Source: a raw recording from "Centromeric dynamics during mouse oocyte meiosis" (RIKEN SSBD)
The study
The collection holds confocal time-lapses of mouse oocytes in meiosis, about SUMO, PIAS ligases, Sgo2 and PP2A at centromeres, and centromeric cohesion.

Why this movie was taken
It is one of several recordings of oocytes expressing mNeonGreen-PIAS(dn)-Rec8f(nc)-CENP-C, a dominant-negative PIAS tethered to kinetochores through what is, by its name, a non-cleavable Rec8 fragment. Companion movies use the fusion with an apparently cleavable fragment. Left: fluorescence, a maximum projection of 10 planes 2.6 µm apart, so depth is lost; green is mNeonGreen on the fusion, magenta is H2B-mCherry (chromosomes). Right: transmitted light, middle plane only. The field is 30 µm (0.119 µm per pixel). There are 147 frames about 6.02 min apart, 0 to 879 min; the stage at the first frame is not recorded. Three frames are missing and black. Jumps of the whole field are probably the microscope re-centring. Images are smoothed, gamma 0.8, with one fixed contrast per channel, so a weak channel may show mostly background; bleaching is uncorrected. This recording was not chosen for what it shows and may be uneventful.

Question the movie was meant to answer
Not stated in the record; presumably, where is the tethered fusion over time, and how do the chromosomes behave in an oocyte expressing it?

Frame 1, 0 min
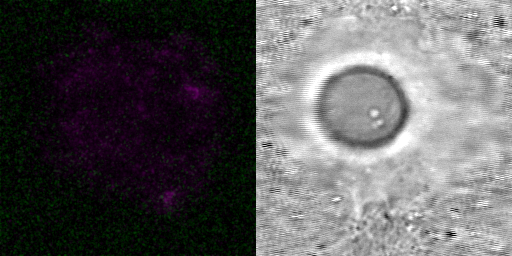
The oocyte is still arrested in prophase I, with its nucleus, the germinal vesicle, intact. In transmitted light the smooth sphere about 10 µm wide, holding a few small vacuoles, is the nucleolus. It sits in clearer nucleoplasm bordered by granular cytoplasm. H2B-mCherry faintly fills an area about 22 µm across, the size expected of this nucleus, with two brighter patches near its edge that are probably chromatin. No individual bivalents are condensed or resolved, and I cannot see a clear chromatin rim around the nucleolus.

In mouse oocytes generally, resumption breaks down the nuclear envelope, the bivalents condense, and a spindle aligns them. At anaphase I, separase cleaves Rec8 cohesin along the arms, while Sgo2-PP2A protects centromeric Rec8 to hold sister chromatids together until meiosis II. CENP-C should anchor the dominant-negative PIAS at kinetochores, impairing SUMO ligation there. A cleavable Rec8 linker would presumably let separase release it at anaphase I; this non-cleavable one should keep it tethered.

The fusion forms no kinetochore foci yet. The signal in its channel is very weak, but it is clearly stronger in the cytoplasm than in the nucleus, so some fusion is probably already made and kept out of the nucleus. Cytoplasmic autofluorescence could give the same pattern, and this frame alone cannot separate the two.

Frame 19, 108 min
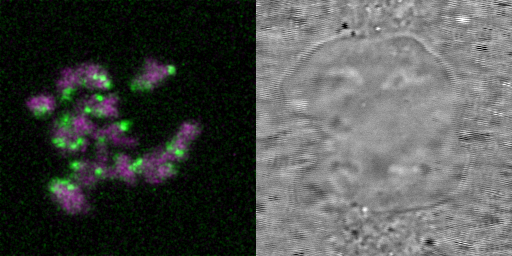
The oocyte has resumed meiosis and is dismantling its germinal vesicle. The nucleolus is still a sharp sphere at 60 min, blurs at 66 min and is gone from the imaged plane from 72 min, so it has probably dispersed as its ribosome-making machinery shut down. By then H2B-mCherry has gathered from a faint nucleus-wide haze into chromatin clumps, which compact further into chunky masses, probably condensing bivalents, some still touching or overlapping in projection. They remain scattered, with no metaphase plate.

The nuclear envelope becomes permeable between 66 and 72 min. The diffuse mNeonGreen-channel signal, kept low in the nucleus until then, starts rising in nucleoplasm free of chromatin and matches the cytoplasm by 78 min, while the cytoplasmic signal hardly changes. PIAS-fusion foci follow at once, a few at 72 min and more than twenty by 78 min, and brighten over the next 20 min or so, many at the edges or ends of the masses, as expected for kinetochores of mouse telocentric chromosomes. The fusion was therefore probably waiting in the cytoplasm and is captured by kinetochores as it leaks in, rather than being newly made at that moment. A creased boundary at 90 min, and a thin one still enclosing granule-free nucleoplasm at 108 min, suggest that membrane remnants persist after this loss of the barrier.

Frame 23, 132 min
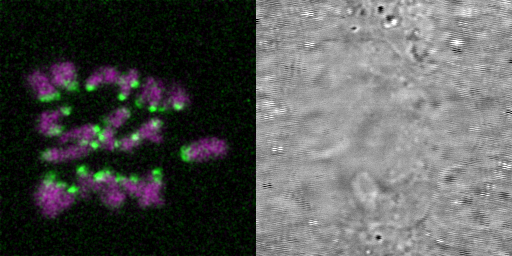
The bivalents are becoming distinct and beginning to orient, an early prometaphase step. Until 126 min they mostly shuffle and separate. In the next six minutes they reorganise into an upper row, a lower row and a middle group, with chromatin-free lanes between. In both outer rows most PIAS-fusion foci face inward while the arms splay outward. An isolated rod, clear of its neighbours since 114 min, likewise keeps its foci at the end nearest the others.

Microtubules are unlabelled, but a growing central microtubule mass is the likeliest cause: in mouse oocytes generally, it carries bivalents to its surface, with kinetochores inward and chromokinesins pushing arms outward. Crowding in projection could exaggerate the pattern. Foci clustered at one end of the rod suggest it is not yet bi-oriented, as is normal this early, and no plate has formed.

The nuclear boundary fades progressively and only traces remain by 132 min, as granules encroach on the former nucleoplasm. The fusion stays on kinetochores without preventing this first reorganisation.

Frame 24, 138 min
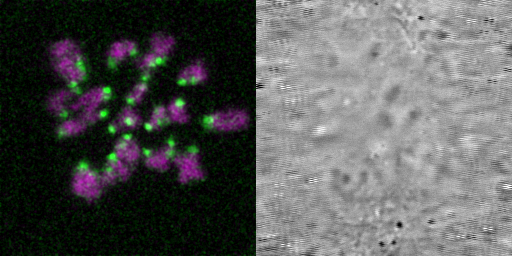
The bivalents have spread into a loose radial array, losing the three rows within six minutes. Around the periphery most PIAS-fusion foci still face inward and the arms point outward, and the isolated rod keeps its foci at its inner end. The rows were therefore probably a passing view of a forming three-dimensional shell, not a lasting arrangement.

This fits the microtubule ball proposed earlier, with bivalents carried on its surface, although microtubules remain unseen. The few bivalents near the centre, some with foci overlying their chromatin, probably lie above or below the ball and are flattened into it by projection.

The crowded lower row has partly opened, and several bivalents now show two separate foci on the same inward side, probably their homologous kinetochore pairs, not yet pulled toward opposite poles. One small central bivalent has foci at both ends, but projection could mimic stretching. No plate or spindle axis is evident, and the fusion remains on kinetochores.

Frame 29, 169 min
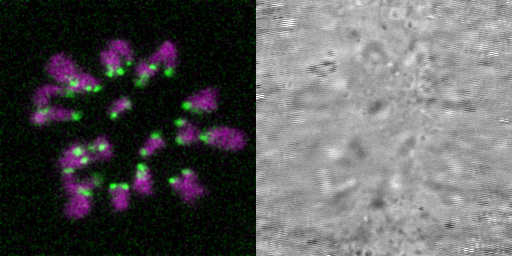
The bivalents have gradually moved outward from a filled radial array to a ring around a largely empty centre. Most of the middle bivalents shift toward the periphery between 138 and 169 min, and the crowded lower group opens into separate chromosomes. The PIAS-fusion foci mostly still face inward and the arms outward; one lower bivalent now shows its two foci side by side on its inner edge.

A closed shell should project bivalents across the middle, so this clearing weakens the earlier shell idea. It probably marks a prometaphase belt, known in mouse oocytes as a ring of bivalents around the early spindle, here viewed roughly end-on. Microtubules are unseen, so this is inference.

One small bivalent stays central with foci at both ends throughout, as does another nearer the ring, making a chance projection less likely. They may be partly stretched, but stable bi-orientation is not shown. The fusion remains on kinetochores without blocking this rearrangement.

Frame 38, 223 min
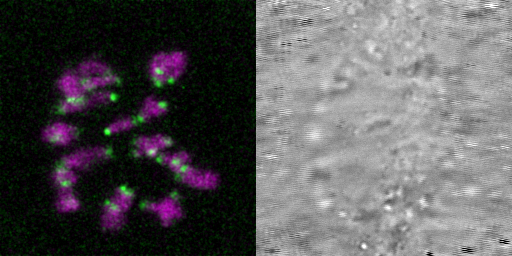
The oocyte is probably starting to turn its bivalents from the ring toward a bipolar arrangement. The ring persists to about 193 min, then breaks up, most clearly between 205 and 217 min. The small central bivalent, its PIAS-fusion foci about 2 µm apart until then, stretches to roughly 3.5 µm by 217 min and stays extended at 223 min. Several neighbours lie nearly parallel, some with foci at both ends.

Sustained stretching suggests opposing microtubule pulls on homologous kinetochores, resisted by chiasmata and arm cohesion. Spindle elongation is a likely cause, though microtubules are unseen and touching bivalents can look like one longer one.

This shared axis lies largely in the image plane, so the earlier end-on belt reading is doubtful unless the structure has since tilted.

Alignment is incomplete: the cross-shaped bivalent near the edge still faces both foci inward, others point differently, and no plate has formed. The tethered fusion has evidently not prevented this apparent bi-orientation.

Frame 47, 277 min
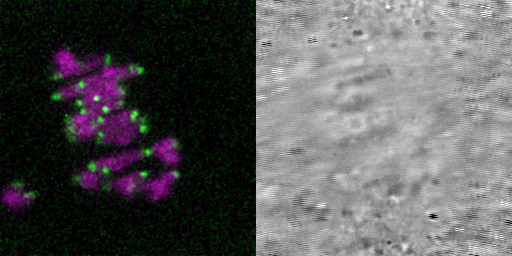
The oocyte is assembling a loose metaphase-like plate in late prometaphase, and bi-orientation is spreading to most bivalents. Between 229 and 253 min neighbouring bivalents turn parallel, many with PIAS-fusion foci at opposite ends, and the remaining ring gap closes into a staggered column by 277 min. A lower bivalent now spans about 7 µm between end foci. Streaks in transmitted light share this orientation. Opposing spindle pulls probably stretch the bivalents across the column, supporting the bipolar reading, although microtubules remain unseen.

The late upper bivalent, its foci still inward at 241 min, approaches haltingly and joins the column by 265 min. Another does the reverse: it lies at the group's edge at 241 min and is several micrometres away by 253 min, where it remains, both foci on its side nearest the others. It probably sits near one pole with both homologues attached toward that pole, an error mouse oocytes often correct. Whether the fusion contributes cannot be judged without a control. Homologues have not separated.

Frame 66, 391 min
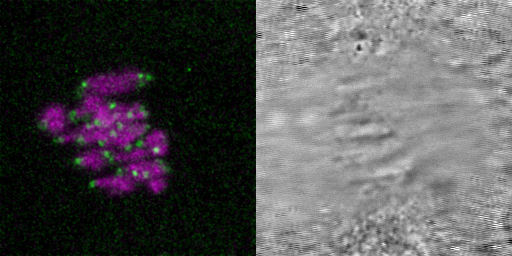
The oocyte is holding its bivalents on a metaphase-like spindle, with most apparently bi-oriented but alignment still unstable. The outlying bivalent probably joins the column by 295 min, as a stretched one appears at the lower edge and none lies apart there. Its foci had faced the group, so kinetochore-led movement along microtubules now seems likelier than my suggestion that it was attached toward the nearer pole.

By 313 min a bivalent displaced on the opposite side has also returned, and the column shortens from about 18 to 15 µm. At 349-355 min one end of a thin bivalent, a PIAS-fusion focus at its tip, is drawn several micrometres beyond the plate face and is back near the plate by 373 min, so poleward pull is strong but reversible. At 373 min many bivalents lie parallel with foci at both ends, indicating tension. Granules bordering a clear, finely streaked zone fit a spindle that excludes organelles.

At least one bulky bivalent has stayed at one edge since 313 min and protrudes poleward from 361 to 391 min; two such bodies overlap around 349 min, so I cannot be sure it is always the same one. Foci on its outer side, clearest at 361-367 min, suggest unbalanced or mono-oriented attachment. By 391 min a second bulky bivalent protrudes on the other face. Homologues remain joined roughly five hours after nuclear breakdown, which is not unusually late for mouse oocytes.

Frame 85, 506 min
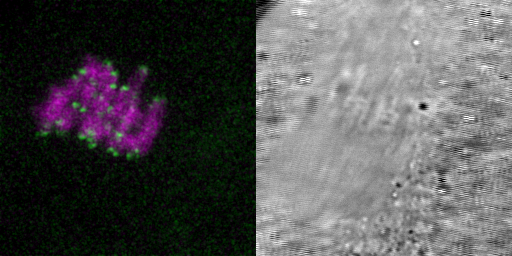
The oocyte has consolidated its metaphase I plate, then turned it, with the homologues still joined. The bulky edge bivalent is drawn back by 409 min and no longer protrudes by 446 min. Another, displaced to the opposite side at 427 min, also rejoins by 446 min. PIAS-fusion foci now line much of both plate faces, so most bivalents are probably bi-oriented and under tension, with the earlier unbalanced attachment apparently resolved.

From about 460 min the bivalents' shared axis swings by roughly 130°, fastest between 488 and 506 min. The fine streaks and the granule-free zone turn with it, so the whole spindle is probably rotating as a unit. In mouse oocytes generally, actin helps move the spindle toward the cortex before anaphase I. The dark corner at 506 min may be the oocyte edge, but re-centring and possible rolling of the whole oocyte leave migration unproven. The fusion remains on kinetochores, as expected before anaphase, so its non-cleavable linker is not yet tested.

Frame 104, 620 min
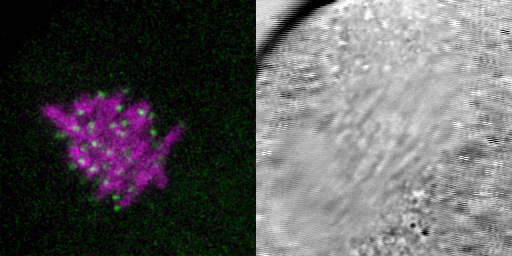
The oocyte is still in metaphase I about nine hours after its nucleus broke down, with its homologues joined. That is within the range known for mouse oocytes in general, but it is later than in five companion oocytes of this dataset: carrying this fusion or its cleavable version, they separate their chromosomes about 6-8 hours after kinetochore foci appear. A delay peculiar to this oocyte is therefore beginning to show.

Spindle rotation almost stops: the shared axis turns only another 10-15° by 566 min, then holds, and the streaks in transmitted light follow it. The curved boundary now in view confirms the suspected oocyte edge. The spindle lies roughly parallel to it. The chromatin-to-edge gap shrinks from about 10 to 6-8 µm, but the middle of the chromatin stays 14-16 µm from the edge, so the narrowing comes mainly from a broader plate and a protruding bivalent rather than cortical migration.

The neat two-faced plate of 524-542 min broadens from 566 min. By 620 min many PIAS-fusion foci overlie chromatin instead of lining its faces. The plate has probably tilted toward the viewer, though loosening alignment is possible. A thin bivalent protrudes poleward from 584 min with a focus at its tip, suggesting strong kinetochore pull. The non-cleavable linker remains untested.

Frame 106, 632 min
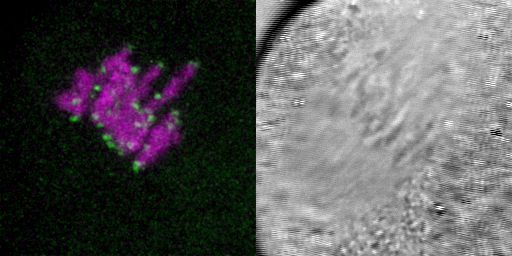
The oocyte remains in metaphase I, but its plate is loosening into staggered bundles of stretched bivalents. By 632 min gaps have opened on either side of the central block, running roughly along the bivalents' shared axis. At anaphase I a gap should instead open across that axis, between two sets of homologues, so I do not read this as segregation.

The thin bivalent moves farther poleward, a PIAS-fusion focus still leading its arm, and a second one protrudes on the same side by 632 min. Unbalanced kinetochore pull is likely, though homologues beginning to part individually cannot be excluded. Foci again line the opposite face, supporting the earlier tilt explanation for part of the broadening; the staggering suggests real misalignment too.

The chromatin shifts nearly 5 µm, but the oocyte edge and the cytoplasmic granules move about half as far the same way. Roughly 2.5 µm remains relative to the cytoplasm, mainly along the spindle axis, so the whole spindle may be sliding a little pole-first, perhaps driven by actin, or the plate may be moving within it. The fusion stays on kinetochores, and the linker remains untested.

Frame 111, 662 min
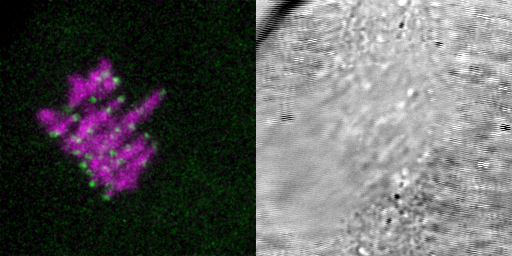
The oocyte is still in metaphase I, its bivalents under tension but jostling along the spindle rather than segregating. The second protruding bivalent comes and goes, drawing back by 650 min, projecting again at 656 min and mostly retracted at 662 min. This favours fluctuating kinetochore pull over the start of homologue separation.

The thin bivalent stays poleward with a PIAS-fusion focus at its tip but no longer advances steadily. Neighbours on its side catch up at 644 min, then lag again. Its chromatin runs back into the plate, so its homologues are probably still linked. At 662 min another chromosome arm protrudes toward the opposite pole.

The lanes between bundles narrow and reopen, always along the bivalents' shared axis, and no gap crosses the plate. Many foci overlie chromatin, consistent with both tilt and stagger. At nearly ten hours after nuclear breakdown, unstable attachments could be sustaining the spindle checkpoint: in bisected mouse oocytes a single bivalent is enough to keep it active [PMC3220673]. However, rare misaligned bivalents are also reported not to stop the first division [PMC3898714], so the link is a guess. The fusion stays on kinetochores, its linker untested.

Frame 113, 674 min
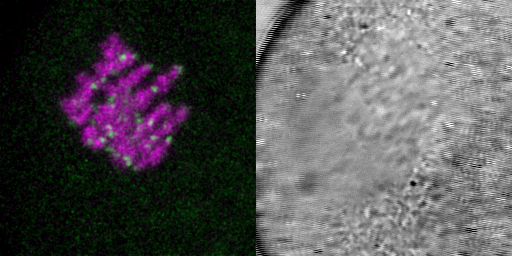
The oocyte remains in metaphase I, and its bivalents become more staggered and drawn out along the spindle without segregating. The upper group, set apart by a lane at 662 min, lines up by 668 min with the chromosome arm protruding toward the opposite pole, forming a long bundle that persists. The plate edge on the thin bivalent's side becomes more comb-like, and at 674 min the thin bivalent looks narrowed near its tip but still runs back into the plate, with PIAS-fusion foci at its tip and partway along. Uneven kinetochore tension on still-linked homologues is the likeliest cause. Early loosening just before anaphase is possible, but no gap crosses the plate; the small hole beside the upper bundle is local.

Fewer foci line the opposite face than at 662 min, and more overlie chromatin, consistent with continued tilt or stagger. The chromatin shifts about 3-4 µm, but the oocyte edge and granules move much the same way, so this is mostly whole-oocyte or field movement, not further spindle sliding. The linker remains untested.

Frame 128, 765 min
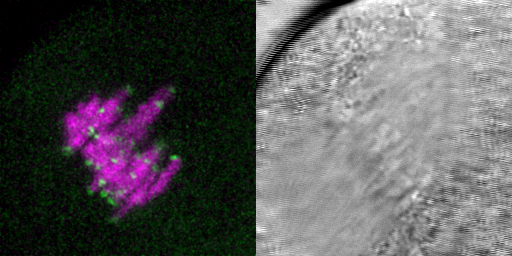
The oocyte is still in metaphase I, now about 11 hours after nuclear breakdown, roughly three hours beyond the slowest companion oocyte, so its anaphase is clearly delayed. Its bivalents keep shifting on the spindle, with no gap crossing the plate. One edge bivalent splits off sideways and poleward by 704 min, stays apart at 722 min, then is drawn back beside the plate by 735-747 min. PIAS-fusion foci mark both its ends at 722 min, so it is probably a stretched, bi-oriented bivalent pulled unequally, not a separated homologue. At 765 min a deep cleft divides the bundles on one side, but it runs mainly along their shared axis.

That axis swings about 25-30° by 722-735 min and largely back by 765 min, with the spindle streaks following. The chromatin stays roughly 6-8 µm from the oocyte edge, and its middle 14-15.5 µm, so there is no progressive cortical migration.

Unstable attachments may be sustaining the checkpoint, but failed homologue release is also possible. Companions with the same fusion do divide, so the fusion alone does not explain the delay. Its linker remains untested.

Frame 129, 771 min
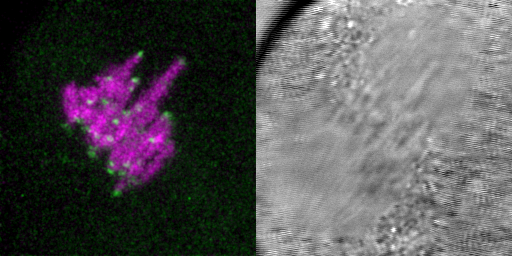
The oocyte remains in metaphase I, with kinetochore pull drawing at least two bivalents farther toward one pole while others stay with the plate. Most of the chromatin's 3 µm displacement is shared with the oocyte edge, so it is mainly whole-oocyte or field movement. Beyond this, the two arms flanking the cleft reach roughly 1-2 µm farther poleward, each with a PIAS-fusion focus at its tip, as expected if kinetochores lead. Both still run back into chromatin, so their homologues are probably still linked.

The lower edge bivalent, separated by a narrow lane at 765 min, now lies closer to its neighbours and no longer protrudes, supporting unequal, fluctuating tension over progressive separation. The cleft persists but narrows toward its base, and still runs along the shared axis rather than across it. This extra stretching could precede anaphase, but one six-minute step cannot distinguish that from continued jostling. The linker remains untested.

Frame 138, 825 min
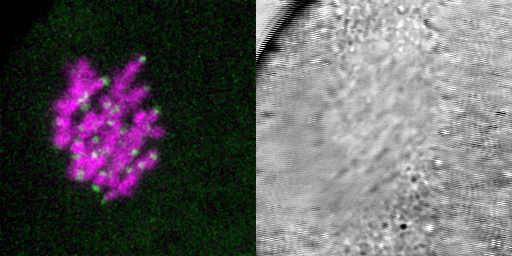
The oocyte stays in metaphase I about 12 hours after nuclear breakdown, and its spindle is probably tilting toward the viewer rather than entering anaphase. The stretching seen at 771 min was transient: by 783 min the two poleward arms have shortened while the plate is still largely side-on, so kinetochore pull fluctuated rather than freed the homologues.

From 789 to 819 min the slanted plate becomes a rounder, lobed disc about 13 by 17 µm. Many PIAS-fusion foci now lie over or between bivalents, with small chromatin-free holes among them, as expected when a plate is seen more face-on. The long spindle streaks give way to mottling, supporting tilt, though real loosening could contribute. At 825 min oblique rods reappear, one again led by a focus at its tip, so the view is not fully end-on.

Separation in depth would be partly hidden, but no two chromosome sets are evident. The delay has become stronger, its cause is unresolved, and the linker remains untested.

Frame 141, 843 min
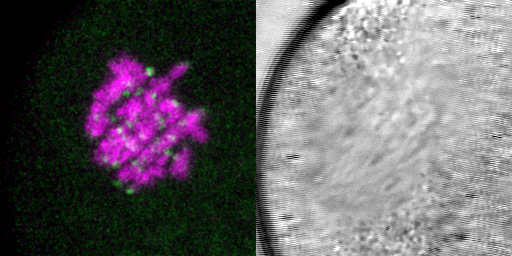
The oocyte remains in metaphase I nearly 13 hours after nuclear breakdown, its bivalents spreading into separated bundles without forming two chromosome sets. From 831 min a lower bivalent stands apart at the plate's edge, and by 843 min a curved cleft sets off a chain of bivalents along the opposite edge. This cleft and the narrow lanes through the centre run mostly along the bivalents' shared axis, so they probably reflect lateral loosening or an oblique view of the plate rather than homologue segregation.

Long streaks become clearer again by 843 min, parallel to the lanes, suggesting that the spindle is still bipolar and no longer tilting farther toward the viewer. The poleward arm persists with a narrowed base, but its tip focus is faint after 825 min, perhaps from depth or bleaching; it could be under tension.

The chromatin moves about 4 µm, mostly together with the oocyte edge, leaving a gap near 7 µm and giving no support for migration toward this edge. The edge curves with a radius of about 24 µm, tighter than the equator of a mouse oocyte, which is generally 35-40 µm in radius, so the imaged section probably lies off the oocyte's centre and the nearest cortex could be above or below. The fusion stays on kinetochores, its linker untested.

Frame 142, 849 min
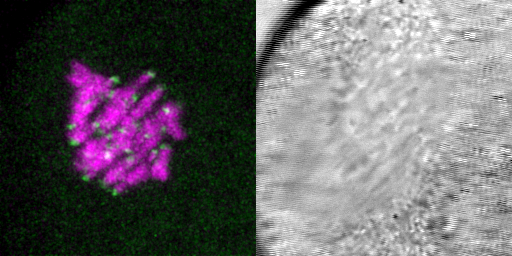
The oocyte is still in metaphase I, and its bivalents have drawn back into parallel, stretched bundles rather than two sets. The chain set apart by the curved cleft at 843 min rejoins its neighbours near one end, and the remaining lane is shorter and straighter, running along the shared axis. This supports lateral loosening over homologue segregation.

PIAS-fusion foci now mark several bundle ends at both faces of the plate, including two at the end of the chain, so opposing kinetochore pulls probably persist, with the spindle perhaps tilted back a little toward side-on. The poleward arm shortens by roughly 1 µm relative to the plate. A second slender arm beside it is better resolved, with a faint tip focus. The first arm's tip focus is clear again, so its fading was probably due to depth or orientation, not bleaching.

Chromatin and oocyte edge shift together by about 3 µm, so this is mainly whole-oocyte or field movement. The linker remains untested.

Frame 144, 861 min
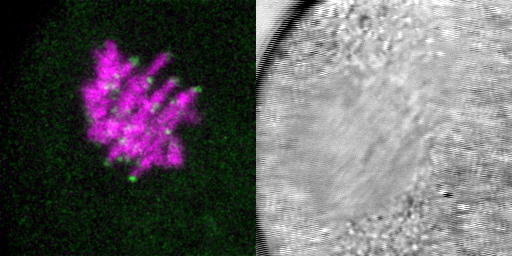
The oocyte remains in metaphase I, with kinetochore pull drawing several bivalents out of the plate toward one pole and at least one toward the other. At 855 min the slender poleward arms are better separated, and by 861 min that face is comb-like, with PIAS-fusion foci at or near the finger tips. On the opposite face a thin arm projects farther, a bright focus leading it. Every finger still runs back into shared chromatin and no gap crosses the plate, so homologues are probably still linked, though premature parting of single pairs cannot be excluded.

The lane beside the former chain closes by 861 min, further evidence that it was lateral loosening. The two foci at the chain's end also disappear from that edge, so bi-orientation there is less evident, perhaps because the chain rolled in depth.

Mostly after 855 min, the chromatin shifts about 2 µm, largely along the spindle axis, with the oocyte edge and granules sharing part of it. The 1-2 µm left over is small: the spindle may be sliding slightly, or the plate moving within it. The linker remains untested.

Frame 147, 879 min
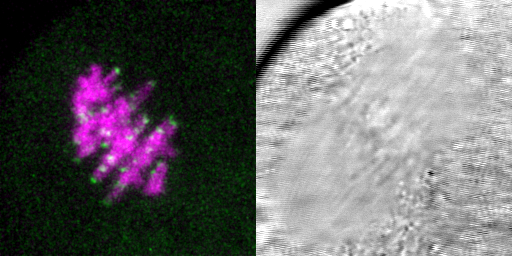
The recording ends with the oocyte still in metaphase I, just over 13 hours after nuclear breakdown, and its bivalents working loose sideways rather than segregating. From 867 min a lower edge bivalent draws apart, and by 879 min it lies alone beside a lane. Its PIAS-fusion foci sit toward one end while its chromatin trails the other way, suggesting unbalanced or mono-oriented attachment; a single parted homologue is possible, but no partner is identifiable.

Elsewhere, long parallel bundles carry foci at or near both ends, so opposing pulls on linked homologues probably persist. The thin arm leading toward the opposite pole at 861 min is no longer so prominent, again fitting fluctuating tension. The lanes deepen along the spindle axis, never across it. The chromatin moves about 3 µm, but the oocyte edge and the granules move with it, so this is whole-oocyte or field movement, not sliding of the spindle or plate.

Without anaphase, the non-cleavable linker was never tested. Companion oocytes with the same fusion divided after about 6-8 hours, so the arrest is peculiar to this oocyte and the fusion alone cannot explain it. Its cause is not shown. Unstable attachment is one candidate; DNA damage, for instance from repeated illumination, is another, since in mouse oocytes it holds meiosis I through the spindle checkpoint without loss of tension across bivalents [PMC5665484].

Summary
In meiosis I, kinetochores pull homologues toward opposite poles while chiasmata and arm cohesion hold them together; separase should end this at anaphase. This oocyte began with an intact nucleus that excluded the weak mNeonGreen-channel signal. At 60-72 min the nucleolus vanished, chromatin condensed and the nucleus became permeable, and the PIAS fusion formed kinetochore foci from 72-78 min. Bivalents formed a radial array by 138 min and a ring by 169 min, kinetochores mostly inward. From about 205 min the ring broke up; bivalents stretched along a shared axis and formed a loose plate by 277 min, probably as the unlabelled spindle became bipolar. Strays rejoined, and the plate was neatest around 446-542 min, as the spindle apparently rotated about 130°, mostly by 506 min. The plate then loosened, and individual bivalents protruded poleward and retracted. Homologues never segregated as two sets by 879 min, about 13 hours after nuclear breakdown.

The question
This movie answers partly. The fusion's location is clear: it is absent from kinetochores at 0 min, enters the nucleus at about 72 min, then stays as discrete foci with the chromosomes to the end, dimming gradually (perhaps bleaching), at kinetochore-like positions (223, 632, 771, 879 min). Chromosome behaviour is clear up to metaphase I: condensation, ring, apparent bi-orientation and an unstable plate, so the fusion does not prevent these steps. Its effect on segregation remains open here. Lanes at 632, 771 and 879 min run along the spindle axis, with no gap across it, so anaphase is not seen and the non-cleavable linker was never tested. In three companion oocytes with the same fusion and two with the cleavable version, chromosomes separate about 6-8 hours after foci appear. The fusion is therefore compatible with anaphase I, and this oocyte is an exception. None of these is a fusion-free control, and PIAS inhibition was not measured, so a contribution to delay or misalignment is neither shown nor excluded.

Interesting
1. The plate degrades after forming, with no anaphase by 13 hours, although companions divide by about 8. The delay is certain, its cause unknown. Unstable attachments may sustain the checkpoint, since a single bivalent can keep it active in mouse oocytes [PMC3220673]; DNA damage, perhaps from imaging, can also hold meiosis I without loss of bivalent tension [PMC5665484]; or homologues may fail to separate. Securin-reporter and Mad2 imaging, checkpoint inhibition, DNA-damage staining, lower light doses and catalytically active or untethered controls could distinguish these.

2. Bivalents stretch strongly, one to about 7 µm at 253-277 min, and thin arms led by foci protrude reversibly (349, 632, 771 min). Kinetochore pull is likely; unusually compliant chromatin or weakened cohesion is a guess, since touching bivalents can mimic one. Chromosome spreads, Rec8 staining, inter-kinetochore distances against controls, and brief nocodazole treatment would test this.

3. The fusion reaches kinetochores abruptly as the nucleus breaks down. The diffuse signal is lower in the nucleus than in the cytoplasm until 66 min, rises in the nucleoplasm from 72 min, and foci follow within minutes, so exclusion from the intact nucleus is now the best explanation, with good confidence. Companions also gain foci as the nucleus breaks down. Cytoplasmic autofluorescence could inflate the early difference. Holding oocytes in prophase, adding a nuclear localisation signal, and imaging uninjected oocytes would test this.

